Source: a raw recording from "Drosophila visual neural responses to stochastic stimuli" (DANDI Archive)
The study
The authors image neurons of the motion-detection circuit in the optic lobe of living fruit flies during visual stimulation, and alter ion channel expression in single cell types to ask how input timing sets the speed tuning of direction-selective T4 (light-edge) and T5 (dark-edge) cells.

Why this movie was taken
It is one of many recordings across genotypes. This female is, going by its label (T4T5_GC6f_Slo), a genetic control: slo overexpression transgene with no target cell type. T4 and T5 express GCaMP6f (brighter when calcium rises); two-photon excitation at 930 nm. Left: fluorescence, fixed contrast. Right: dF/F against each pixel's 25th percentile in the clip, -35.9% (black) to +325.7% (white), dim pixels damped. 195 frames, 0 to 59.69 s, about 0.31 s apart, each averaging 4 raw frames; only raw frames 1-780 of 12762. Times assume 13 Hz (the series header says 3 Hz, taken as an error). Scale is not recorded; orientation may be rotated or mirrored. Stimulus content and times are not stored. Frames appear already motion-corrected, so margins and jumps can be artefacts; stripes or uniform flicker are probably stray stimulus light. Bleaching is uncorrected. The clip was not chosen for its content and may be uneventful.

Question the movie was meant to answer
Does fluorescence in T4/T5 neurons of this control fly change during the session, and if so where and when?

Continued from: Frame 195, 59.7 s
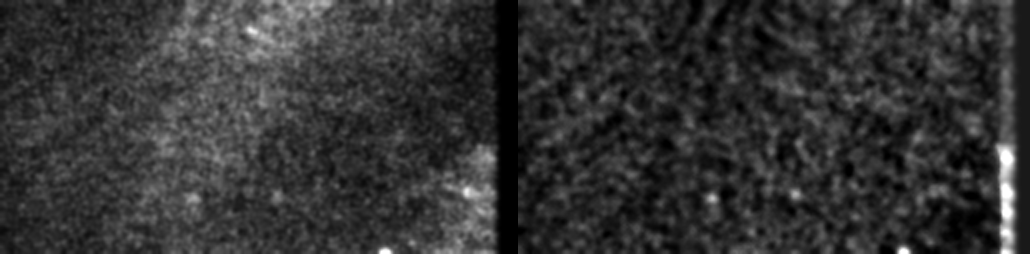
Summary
T4 and T5 dendrites compare differently timed inputs from neighbouring points in visual space; in other recordings, preferred-direction motion depolarises these cells and admits calcium, which GCaMP6f reports. Here the labelled neurites rest for most of the minute but brighten in three bursts, peaking at 8.0, 31.7 and 56.0 s. Each burst includes the same fibre and swelling at the band's edge, probably one cell, with the swelling's region rising 70 to 77%. Each starts in the lower band or at the swelling and reaches the upper band about a second later, as a stimulus moving across the retinotopic lobula plate would make it do. The bursts repeat about every 24 s, and two other control flies are active near the same times, so a repeated visual stimulus is the likely cause. A compact spot and its neighbours also faded together over the first 1.2 s. Movement is real but separate: the tissue was displaced sideways in single samples from 26.2 s and often after 41.8 s, and the plane probably drifted slowly in depth.

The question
Yes, fluorescence changes locally and repeatedly. The clearest places are the band-edge fibre and swelling (7.7–9.2, 31.4–32.6 and 55.7–57.2 s), the lower band (7.4–8.6 s, weaker at 31.4 s), the upper band (8–10 and 32.3–35.4 s) and a mid-band spot (56.3–57.2 s). Calcium entry explains them best, because they recur on a 24 s cycle, rise and fall in order, and survive when sideways shifts are allowed for; focus shifts alter their detail. Between bursts the band is near baseline. A slow change of the whole field, similar in dim and bright tissue and shared with other flies, is probably stray stimulus light. The margin strip comes from registration, and the corner-process and border-spot changes are mostly movement. The clip covers only the first 6% of the recording and, without stimulus content, cannot show whether tuning is normal.

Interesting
First, each burst coincides with the start of a slow rise in the stray light. A bright edge sweeping across the screen would brighten the room gradually and drive T4 cells in sequence; this is a guess, because T4 and T5 share the label and the stimulus is not stored. Confidence in a stimulus-locked response is high, in a T4 response to a bright edge low. Matching the bursts to the stimulus record would test it.

Second, the third burst recruits different neurites from the first two: parallel flank fibres and a mid-band spot, but hardly the usual upper spot. A slowly drifting focal plane is the likeliest reason, with moderate confidence; adaptation or a change in the stimulus could also contribute. Volumetric imaging with a calcium-insensitive red fluorophore would separate them.

Third, sideways jumps become frequent after 41.8 s. They do not keep the 24 s rhythm, although one overlaps the third burst. Fly movement could cause them, and in other studies behavioural state alters motion-sensitive neurons. Confidence that they are behavioural is low to moderate; registration error remains possible. Filming the fly and checking unregistered frames would test it.

